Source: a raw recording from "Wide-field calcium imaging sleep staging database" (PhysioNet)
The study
A collection of widefield GCaMP recordings from 12 mice at 16.81 Hz, divided into 10 s epochs that the authors scored as wake, NREM sleep, REM sleep or artefact.

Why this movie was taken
It is one recording of many in a sleep-staging collection. This minute of mouse Ms5 was picked to include a change of state if there was one, not for what it shows, so it may be uneventful. The authors scored 0-30 s as NREM and 30-60 s as REM; labels cover whole 10 s epochs, so the exact moment of any change is not given. The single panel shows the whole dorsal cortex, front apparently up, with black outside the brain. Grey level reports the processed GCaMP calcium signal: mid-grey baseline, white +1.8%, black -1.8%, one contrast for the whole movie. The whole-brain mean appears to have been removed, so shared slow waves are hidden and regions can look opposed. Single cells are not resolved. There are 504 frames over 60 s, each the mean of 2 (about 0.12 s per frame). Enlarged 4-fold; scale, exact genotype and any stimulus are not given.

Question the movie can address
How does the spatial pattern of cortical calcium signal vary over this minute, and does it differ between the epochs scored as different states?

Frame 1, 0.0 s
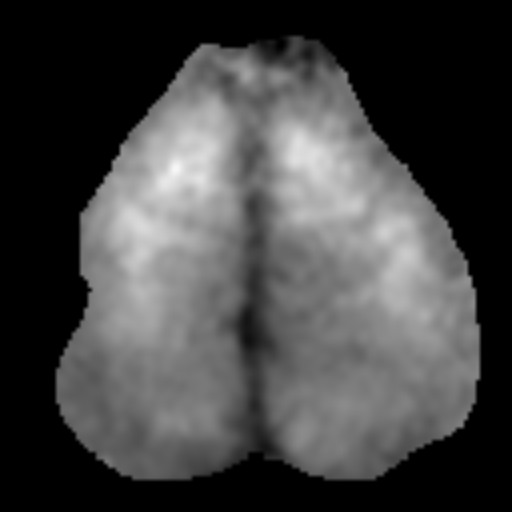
The mouse's dorsal cortex is a sheet of interconnected areas: motor cortex toward the front, somatosensory cortex behind and to the side, retrosplenial cortex along the midline and visual cortex at the back. When neurons fire, calcium enters through voltage-gated channels and GCaMP brightens, so each patch pools the activity of many cells and their processes. The genotype is not given, so which neurons carry the sensor is unknown. Thalamic loops and long-range cortical axons, including callosal fibres, coordinate these areas. In NREM sleep generally, neurons alternate between firing and silence as slow waves; in REM, cholinergic drive rises while noradrenaline and serotonin fall, and cortical patterns reorganise. This minute, scored NREM then REM, tests whether such a reorganisation shows.

In this opening NREM-scored frame, frontal-motor cortex and an arc of lateral somatosensory cortex are active above the brain-wide average in both hemispheres, while medial parietal and visual areas sit near or slightly below baseline. The near mirror symmetry fits callosal or shared thalamic coupling, probably one phase of a slow wave. The dark midline follows the sagittal sinus; with little sensor there, mean subtraction could push it negative during a widespread rise, so it need not mean silenced neurons.

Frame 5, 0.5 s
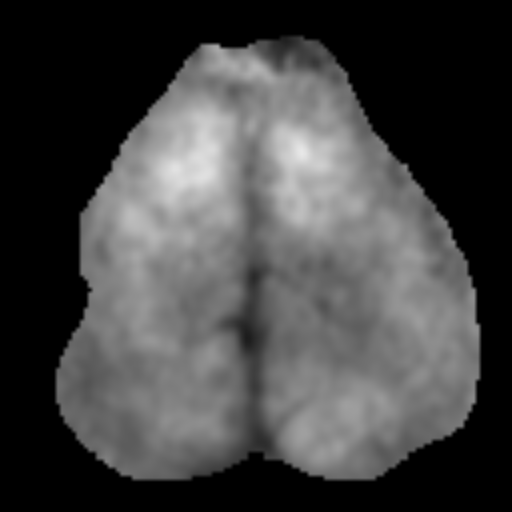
The lateral somatosensory areas are leaving the shared active phase while frontal-motor cortex stays in it. Over half a second the somatosensory arc fades progressively toward the brain-wide average, most clearly in one hemisphere, while both motor areas stay high with only small internal rearrangements. Because neighbouring areas diverge, mean subtraction alone cannot explain the fading. Probably somatosensory neurons have reduced their firing, with calcium extrusion and GCaMP's slow release of calcium spreading the decline over several frames, while recurrent or thalamic input still sustains motor cortex.

Visual cortex rises modestly over the same interval, more in the hemisphere where the arc fades most. That could be local recruitment, or partly a relative gain as the subtracted mean falls. Medial parietal cortex between them stays low, so there is no continuous wave travelling from front to back. Other work describes slow waves that often start frontally and propagate, but half a second shows only areas falling out of step.

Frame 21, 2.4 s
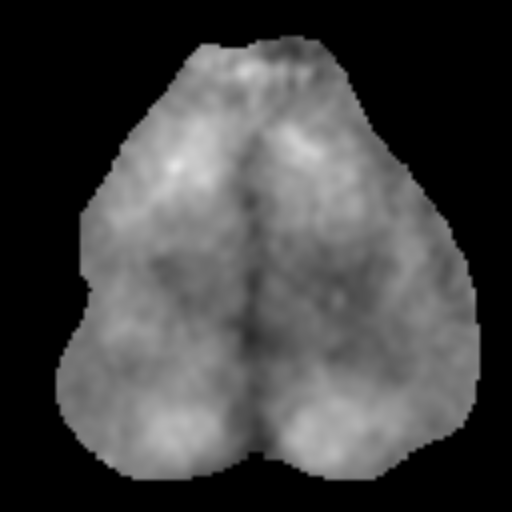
Activity is shifting from frontal-motor cortex toward visual cortex, and both hemispheres take part. Motor cortex declines gradually but stays well above the brain-wide average, shrinking to smaller active cores. Visual cortex strengthens first in the hemisphere where it was already rising, and the other side catches up by 2.4 s. Mean subtraction shifts every area equally, so this divergence is a real regional difference, though visual cortex's absolute rise remains uncertain.

The withdrawal of lateral cortex is not steady: from about 1.3 s lateral frontal cortex brightens again in one hemisphere, by roughly 0.25%, and only weakly in the other. A local burst there, perhaps in orofacial sensorimotor circuits, would fit. Between front and back, medial somatosensory and parietal cortex sinks below average on both sides and is lowest around 1.5-2 s, so there is still no sign of a wave crossing from front to back. Shared thalamic or callosal input probably pairs the hemispheres. The drift lasts almost two seconds, longer than a typical single delta wave, and may reflect slower modulation of excitability. Vessel branches crossing the parietal dip darken around 1 s and fade by 1.7 s, so residual blood absorption or slight movement may contribute there.

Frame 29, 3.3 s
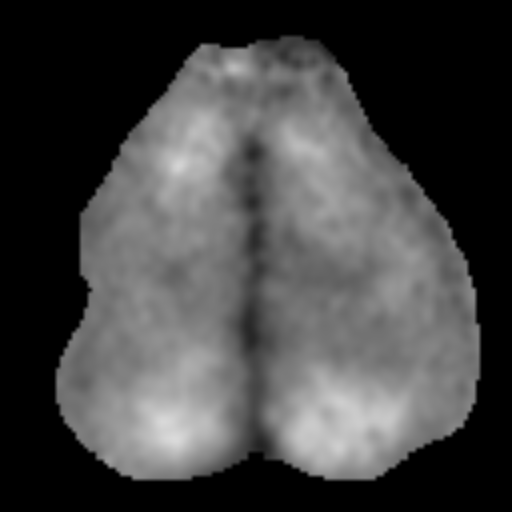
Visual cortex overtakes frontal-motor cortex as the most active region of the sheet. Over this second both visual areas brighten in place, to about 0.7% above average, while the motor areas and the adjoining lateral band sink toward the brain-wide average. Motor cortex nevertheless keeps cores of about 0.4-0.6%, so activity is shared between back and front rather than handed over. The medial somatosensory-parietal dip fills in, more completely in the hemisphere that was less depressed. Motor and parietal signals therefore move in opposite directions, which mean subtraction cannot create.

The parietal areas stay at or below baseline and no active front crosses them, so a slow rebalancing between areas still fits better than a travelling wave. Recurrent and thalamic excitation probably sustains visual firing on both sides, and GCaMP's slow decay smooths it; retinal drive cannot be judged here. The anterior midline darkens as well, which could reflect sinus blood or a rising subtracted mean, so it is not evidence of neuronal silencing. All of this occurs within NREM-scored sleep, showing that regional balance can shift without a scored state change.

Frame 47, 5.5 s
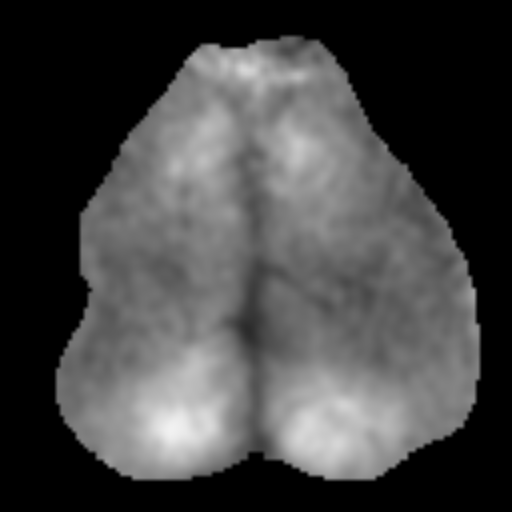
Visual cortex holds its high activity for another two seconds while somatosensory-parietal cortex falls away again, leaving active regions at the back and front separated by a quieter middle. The visual signal strengthens and reaches forward near the midline in one hemisphere; in the other it peaks around 4.1-4.4 s, then eases slightly. Both motor areas keep cores about half a percent above average, and one of them strengthens again around 4.6 s. The lateral somatosensory band lost its remaining activity, and the parietal refilling did not last.

A plateau this long probably reflects sustained network excitability, or many bursts blurred together, rather than one prolonged up state. Thalamic or callosal coupling could keep the hemispheres paired while local circuits set the unequal peaks. The anterior midline pales while its posterior part stays dark, so a uniform mean shift cannot explain it; local sinus blood is likelier. Vessel lines sharpen over parietal cortex, so blood absorption may deepen the dip there.

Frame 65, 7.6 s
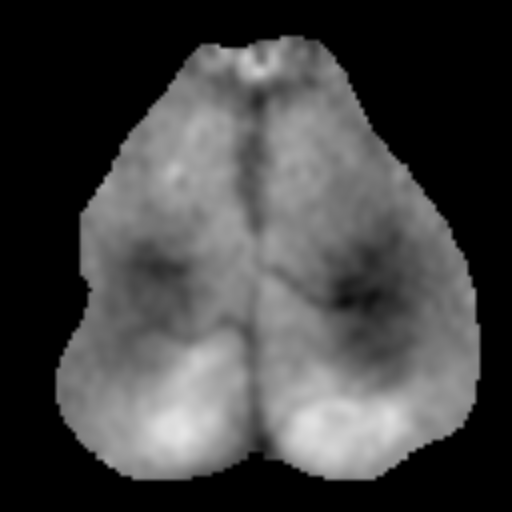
Somatosensory cortex now drops well below the brain-wide average in both hemispheres, to about -0.6% on one side and -0.9% on the other, while medial parietal-retrosplenial cortex beside it recovers to about baseline or slightly above. The quiet middle therefore splits: the low signal concentrates laterally, probably around barrel and limb areas, from about 6.2 s onward. Visual cortex stays high throughout and the motor cores weaken. From about 6.5 s the lateral edge of frontal cortex brightens on both sides, by nearly half a percent on the side with the shallower low, so activity rises on both flanks of the falling area.

Bilateral timing fits reduced shared thalamic or callosal drive to somatosensory neurons. In the deeper hemisphere, however, darkening first sharpens along a vessel and its branches, then broadens into the tissue over about a second. Rising blood volume could produce that pattern by absorbing light, so residual haemodynamics may contribute substantially. In other work, blood volume rises a second or more after neuronal activity, but no preceding somatosensory burst is visible here. Neuronal quieting and blood absorption cannot be separated in this signal, and all of this remains within NREM-scored sleep.

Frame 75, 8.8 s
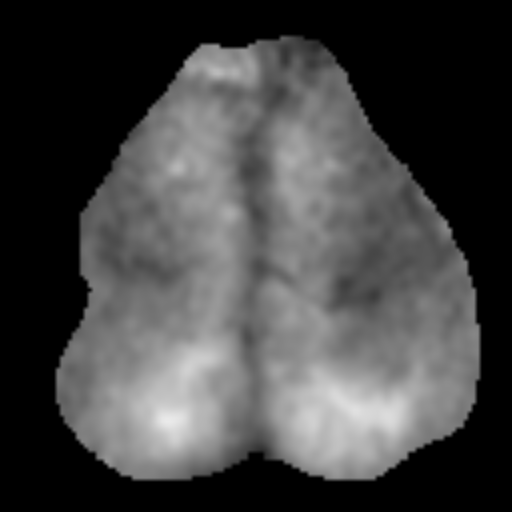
Somatosensory cortex starts to come out of its low phase in both hemispheres while visual cortex stays high. The dip is deepest around 7.9 s, then lifts mostly between 8.1 and 8.6 s. The recovery reaches backward: the anterolateral border of visual cortex brightens with it on both sides, by about 0.3-0.4%, from just below baseline to above it. Lateral frontal cortex does the opposite, losing its brief rise, and motor cortex does not brighten, so a shift in the subtracted mean cannot explain the rebound. Somatosensory and neighbouring posterior neurons probably resumed firing together, paired by thalamic or callosal input, as lateral frontal circuits fell quiet.

Recovery is incomplete, regaining roughly a third of the depth, and a weaker low remains toward lateral frontal cortex on both sides. The low has therefore partly moved forward rather than simply refilled. In the deeper hemisphere a narrow vessel branch stays visible, but its dark outer end pales as fast as the tissue around it. Speed alone therefore does not show that the dip was neuronal; fast blood change or slight movement could share in it. This reorganisation also falls within NREM-scored sleep.

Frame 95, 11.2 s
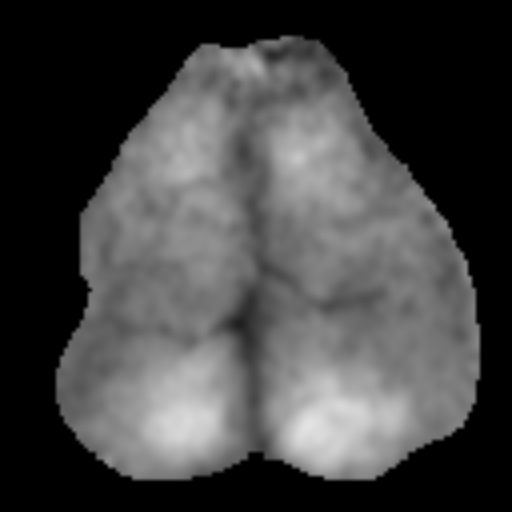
Somatosensory cortex continues its return toward the brain-wide average in a second step. The low signal persists in both hemispheres until about 10.0 s, then fades over roughly a second to about -0.2 to -0.3%. Somatosensory neurons probably regain excitatory drive gradually, again on both sides. Meanwhile medial parietal cortex slips slightly, levelling the middle of the sheet, and motor and lateral frontal cortex begin to strengthen on both sides by 11.2 s. Visual cortex stays high, although in one hemisphere it peaks around 9.7-10.4 s and then eases.

Between 10.9 and 11.2 s, vessel branches sharpen in both hemispheres and the posterior sinus darkens. A hidden brain-wide calcium rise could do this, because subtracting a larger mean pushes sensor-poor vessels negative; local blood changes or slight brain movement could contribute, especially as the sinus darkens unevenly. The branch also sharpened briefly around 9 s, so its darkness comes and goes within seconds.

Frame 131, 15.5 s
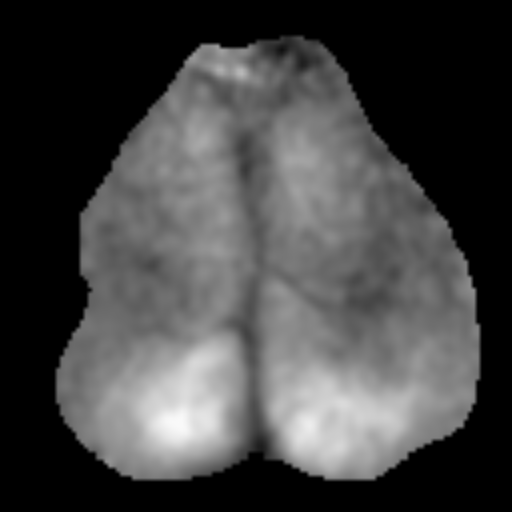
Frontal-motor and posterior cortex trade dominance again. Motor cortex strengthens and spreads laterally on both sides by 11.9 s; one hemisphere peaks near 12.5 s and fades, while the other stays high until about 14 s. Visual activity dips in both hemispheres as motor cortex peaks, to about 0.7-0.8% near 12.4 s, then recovers. It grows most in one hemisphere, reaching forward along the midline into medial parietal-retrosplenial cortex by 15.5 s. Slow changes in thalamic or neuromodulatory excitation probably shift the balance; one repeat does not establish a rhythm.

Somatosensory-parietal cortex's near return to baseline at 11.2 s proved brief. A low band crosses both hemispheres by 11.9 s, and by 15.5 s only its lateral part remains, deeper in one hemisphere. The medial-lateral split seen at 7.6 s has therefore recurred, perhaps because retrosplenial neurons couple more closely to visual areas than to somatosensory ones.

Vessel branches fade by 12.6 s, sharpen by 13.4 s and fade again by about 14.3 s. Such quick reversals favour hidden brain-wide calcium swings or slight movement over slow blood-volume changes. The epoch remains NREM-scored.

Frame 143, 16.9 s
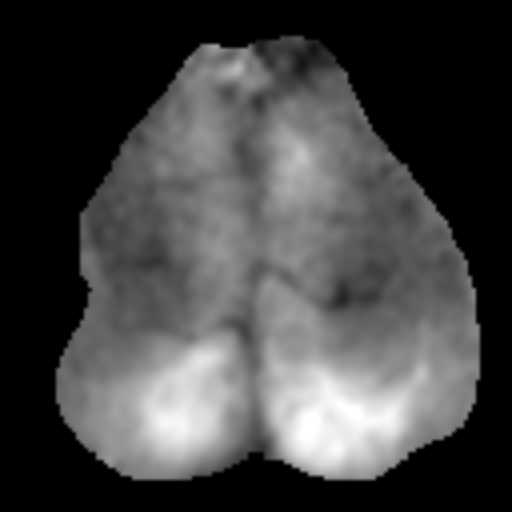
Visual cortex recruits more activity on one side, in the hemisphere with the deeper somatosensory low. It was the weaker visual side at 15.5 s. From about 16.2 s it brightens progressively, and by 16.9 s it at least matches its partner, with a lateral arm that probably covers higher visual areas. The opposite visual cortex stays high with little net change, so a mean shift cannot explain the gain. Local recurrent excitation, or thalamic input stronger on that side, probably adds firing to a state the hemispheres otherwise share.

Lateral somatosensory cortex falls further in both hemispheres and the low spreads toward lateral frontal cortex, while medial cortex stays nearer baseline and one motor area regains a modest core. The medial-lateral split is therefore deepening.

The parietal vessel branch fades around 16.2 s, then sharpens with a focal dark spot, yet the posterior sinus stays paler than at 15.5 s. That mismatch weakens my hidden brain-wide swing explanation; local blood changes or slight movement fit better here. The epoch remains NREM-scored.

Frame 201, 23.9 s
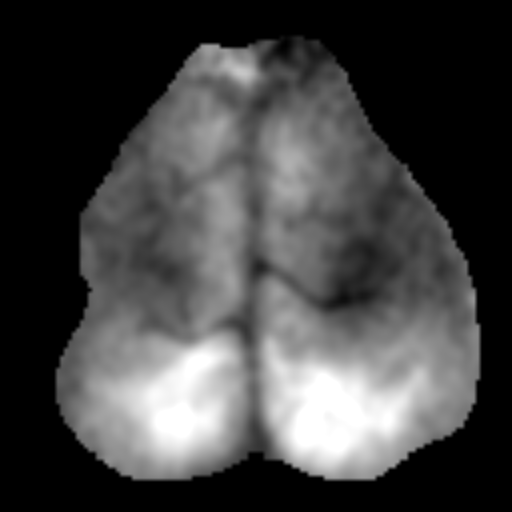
Visual cortex strengthens its hold on the sheet, and the one-sided gain seen at 16.9 s becomes bilateral. Its signal eases slightly around 19.2 s, then broadens in both hemispheres from 20.4 s and peaks around 22.5-23.5 s, when large parts reach the display limit and hide any further rise. Motor cortex weakens to near baseline by 21.6 s and regains only a modest core, mainly in one hemisphere, by 23.9 s. The shallower somatosensory low partly recovers, while its partner drifts slowly deeper throughout; both sink further from 22.7 s. Medial cortex stays near baseline.

Excitation is probably building in visual networks. In other mouse work, an occipital pattern grows steadily more frequent over the 20 s before REM begins and dominates during REM (PMC9653484). The timing here would fit, but this epoch is still scored NREM and posterior dominance began early in it.

By 23.9 s, vessels in both hemispheres and much of the midline sinus have darkened together. This revives a hidden brain-wide calcium rise as an explanation, alongside widespread blood-volume change or movement; blood may also exaggerate the somatosensory low where it adjoins the parietal branch.

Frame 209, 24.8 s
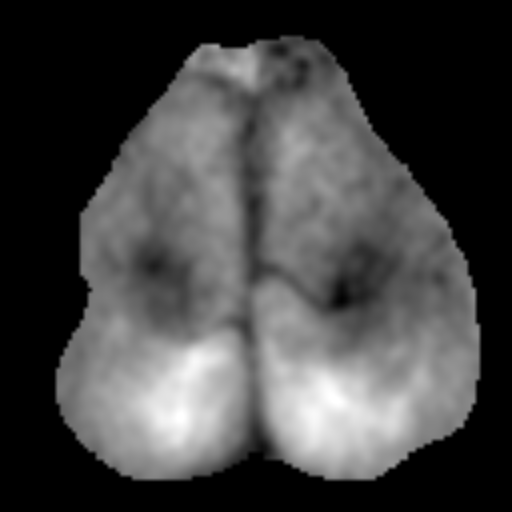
Visual cortex loosens its hold as the broad lateral low shrinks to a focus in each somatosensory cortex. Over about a second, the visual signal in both hemispheres eases from the display limit but remains the highest on the sheet. Lateral frontal and outer somatosensory cortex meanwhile rise toward the brain-wide average, and the motor cores even out into their surroundings. Because visual and lateral areas move in opposite directions, a mean shift alone cannot explain the levelling. Excitation is probably spreading more evenly as visual drive relaxes.

By 24.5 s, the previously shallower somatosensory low has condensed into a compact focus roughly mirroring its partner. No clear vessel runs through it, so paired quieting of a limb or barrel area is plausible there; the partner still adjoins the parietal branch, where blood may deepen it.

The anterior sinus darkens while several vessel branches fade, so the hidden brain-wide rise I revived at 23.9 s cannot alone explain these vessel changes. The epoch remains NREM-scored.

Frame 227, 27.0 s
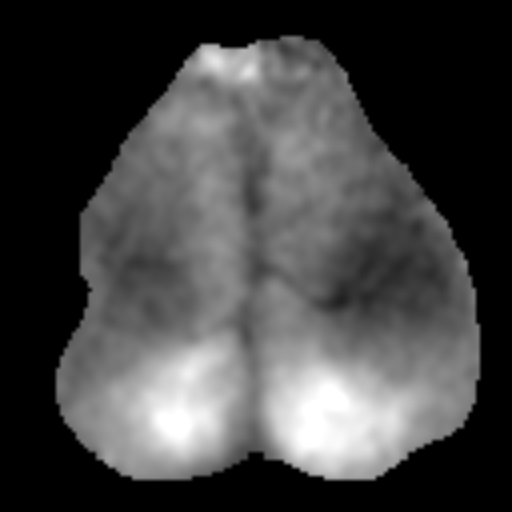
Visual cortex tightens its hold again while the somatosensory lows broaden, so the more even balance I inferred at 24.8 s was brief. Visual cortex changes little until about 25.9 s, then strengthens in both hemispheres, and by 27.0 s its cores reach the display limit, more extensively on one side. Over the same second, the low in that hemisphere spreads outward across lateral somatosensory cortex, while its partner loses its compact focus and becomes shallow and diffuse. The opposite directions indicate real regional divergence, probably from recurrent or thalamic excitation favouring visual networks as somatosensory drive falls.

The spot at the end of the parietal branch lightens even as tissue beside it darkens, so that vessel's shadow alone cannot explain the broader low; neuronal quieting is likelier. The midline sinus also pales, the opposite of what a hidden brain-wide rise should do. A falling subtracted mean could therefore inflate the visual gain, though local blood change remains possible. The epoch is still scored NREM, so posterior dominance is already strong before the REM label begins.

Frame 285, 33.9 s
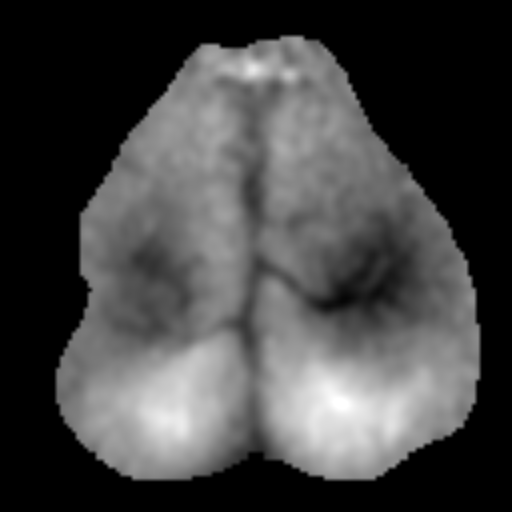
Visual cortex carries its dominance across the boundary between NREM and REM scoring, with no abrupt reorganisation there. Its activity broadens in both hemispheres until about 29.2 s, eases by 30.4 s, recovers on both sides by 31.6 s, then relaxes again to about 1% by 33.9 s while staying highest on the sheet. Recurrent or thalamic excitation probably sustains it; the REM-related rise in cholinergic drive known from other work could add support, but the posterior bias was already established.

Somatosensory cortex first becomes shallower and more diffuse. Between about 30.6 and 32.1 s the deeper low drops by roughly a third of a percent, and its partner by about half as much; both then condense to a focus as lateral frontal cortex rises toward, but stays below, the average. Paired quieting remains plausible. In the deeper hemisphere, however, the parietal branch and fine branching lines darken almost together with the tissue, so my preference for neuronal quieting at 27.0 s was too strong. In other mouse work, blood volume climbs for tens of seconds during REM (PMC7758068), and residual absorption could deepen this low.

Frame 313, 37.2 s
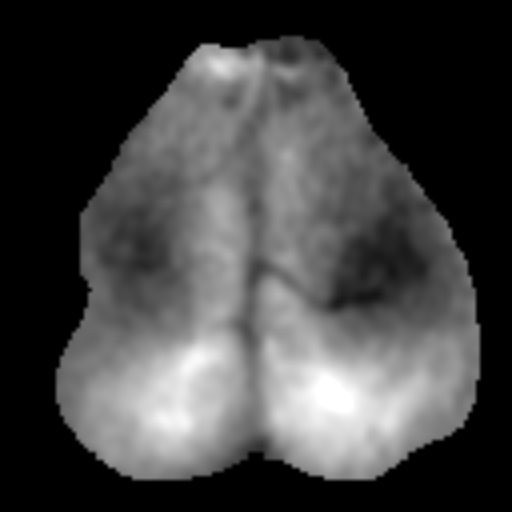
The cortex separates into an active medial-posterior network and a quiet lateral one, in both hemispheres and within REM-scored sleep. From about 34.4 s, lateral frontal and outer somatosensory cortex sink below the brain-wide average, reaching about -0.75% frontally by 36 s and reversing the rise noted at 33.9 s. Over the same time a strip beside the midline, probably retrosplenial and medial motor cortex, brightens on both sides to about 0.4% near 36 s. By 37.2 s it has faded back to baseline on one side and persists on the other. Visual cortex changes little until about 36 s, then strengthens; by 37.2 s it reaches forward toward that strip and touches the display limit on one side. Shared thalamic or callosal input probably pairs the hemispheres. Other mouse work reports occipital and retrosplenial activation in REM (PMC9653484), but a similar split appeared here in NREM, so it does not mark REM by itself.

In the deeper hemisphere, fine branching lines blur between about 36 and 37 s while the low persists, so large vessels cannot explain all of it; neuronal quieting or diffuse capillary blood could. One side of the frontal pole darkens, possibly through local blood change or slight movement.

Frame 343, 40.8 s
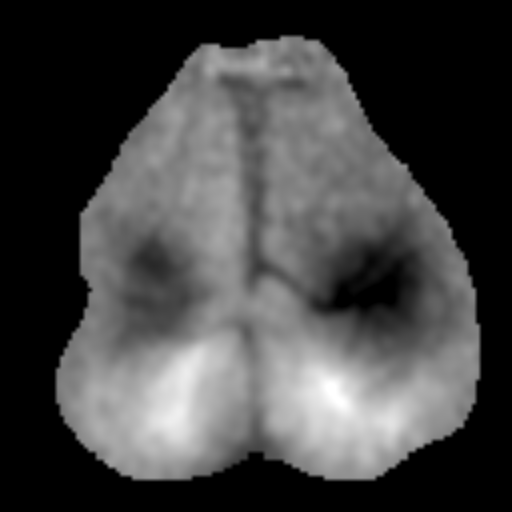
Visual cortex surges once more and then gives way as the quiet state contracts onto the somatosensory cores. Both visual areas strengthen to about 1.4% around 38.5-39.2 s, with parts at the display limit, then ease from 39.5 s to about 1.0%. Lateral frontal cortex returns steadily toward the average, nearly reaching it in one hemisphere, and outer somatosensory cortex recovers only partly, so the medial-lateral split described at 37.2 s was brief. The medial strip blends into its surroundings. The somatosensory low meanwhile condenses in one hemisphere without deepening, and in the other deepens to the display floor in places by 39.0-39.6 s, then reaches back toward anterior visual cortex. These opposite changes cannot come from mean subtraction alone.

Lateral networks probably regain excitation while limb or barrel circuits stay suppressed on both sides. In the deeper hemisphere, the parietal branch darkens along with the low, fine dark branches radiate from it and its growth takes seconds, so blood absorption probably adds to any neuronal quieting. Similar condensation appeared at 24.8 s in NREM, but without this much deepening; the stronger low may be REM-related, though one episode cannot show that.

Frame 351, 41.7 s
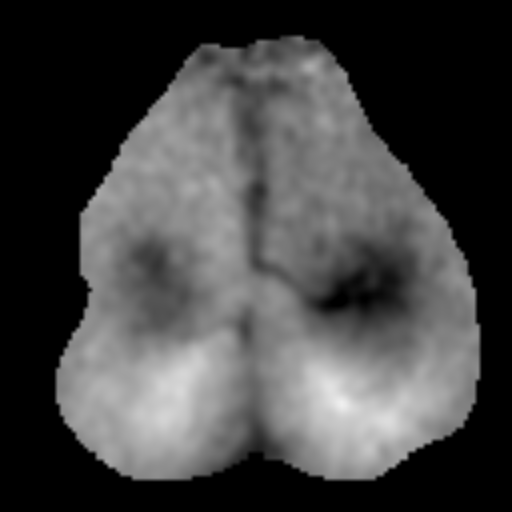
The cortex is levelling out within REM-scored sleep: visual cortex loses activity as somatosensory cortex begins to come out of its low on both sides. Both visual areas dim progressively over about a second, leaving only a small bright core in one hemisphere, yet they remain the most active areas. The somatosensory low loses about a fifth of its depth in the deeper hemisphere and about a quarter in its partner, and lateral frontal and outer somatosensory cortex brighten beside it, most in the partner's hemisphere. Because visual and somatosensory signals move in opposite directions, mean subtraction alone cannot explain the levelling.

Probably recurrent or thalamic drive to visual networks is relaxing while lateral somatosensory and frontal neurons resume firing. As the tissue lightens in the deeper hemisphere, the parietal branch stays equally dark. This supports a mixed origin, with rapidly reversible neuronal quieting on top of more persistent blood absorption, although fast blood-volume change cannot be excluded. A similar levelling occurred at 24.8 s in NREM, so it does not distinguish REM.

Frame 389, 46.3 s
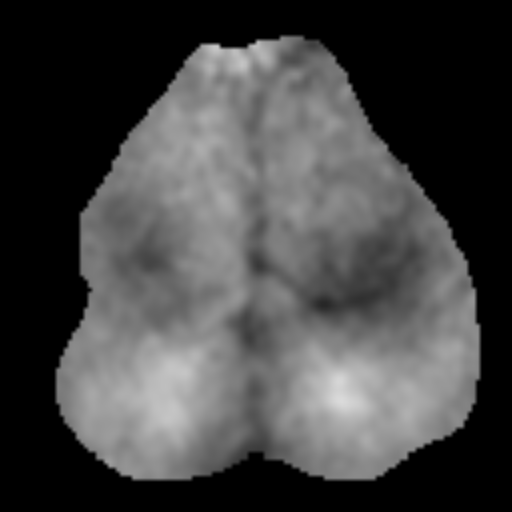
The cortex continues to level out within REM-scored sleep, but the hemispheres do so on different schedules. Visual cortex loses activity sooner in the hemisphere with the shallower somatosensory low. On the other side it stays strong until about 43.3 s, then contracts to a modest core that fluctuates until 46.3 s. Shared drive to visual networks is probably waning, while local recurrent excitation prolongs activity on that side. Motor cortex also parts company: on that same side it sinks to about -0.3% around 43-44 s while its partner stays slightly above average, and it recovers by about 46 s.

The deeper somatosensory low eases gradually throughout. Its partner first sharpens again to a focus around 42.5-43.3 s and fades mainly after 44.7 s. By 46.3 s a weak low reaches toward lateral frontal cortex on that side, so recovery is incomplete.

In the deeper hemisphere the tissue leads and the parietal branch follows, beginning to pale only from about 43.5 s and remaining visible. That lag suits neurons recovering first and blood volume falling later, though slow blood change could explain both. Relaxation of the posterior pattern while REM scoring continues shows that strong visual dominance is not a constant feature of this state.

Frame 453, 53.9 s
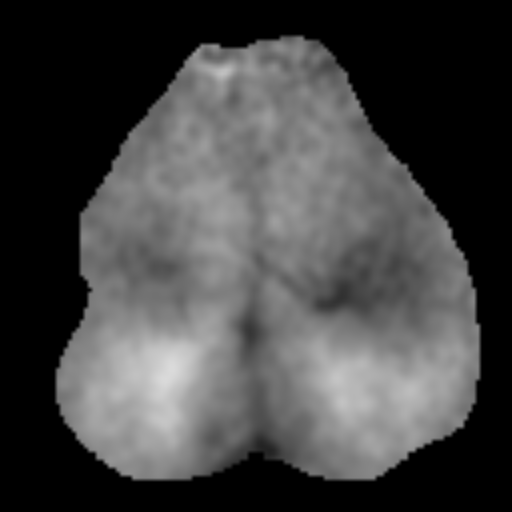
Visual cortex regains dominance within REM-scored sleep, but the leading hemisphere switches and the active zone begins to move. On the side with the shallower somatosensory low, where visual activity waned first, the signal builds from 46.3 s, is strongest around 51.4-52.6 s, then eases slightly. Its partner loses its compact core and settles into a broader, weaker signal. In both hemispheres the most active zone now lies farther forward than in NREM, and farther lateral on the weaker side, while posterior visual cortex there falls to about the brain-wide average. Activity has probably passed from primary visual toward higher visual areas. The switch involves opposite changes, so a shared mean shift cannot explain it; local excitability or unequal thalamic input may decide which side leads.

The levelling was also temporary. The deeper somatosensory low softens until about 48.8-50.1 s, then deepens again by 52.6 s. On the other side, the low spreads along lateral cortex before shrinking to a weak focus by 53.9 s. The parietal branch lightens and darkens along with the deeper low, favouring a blood or movement contribution there.

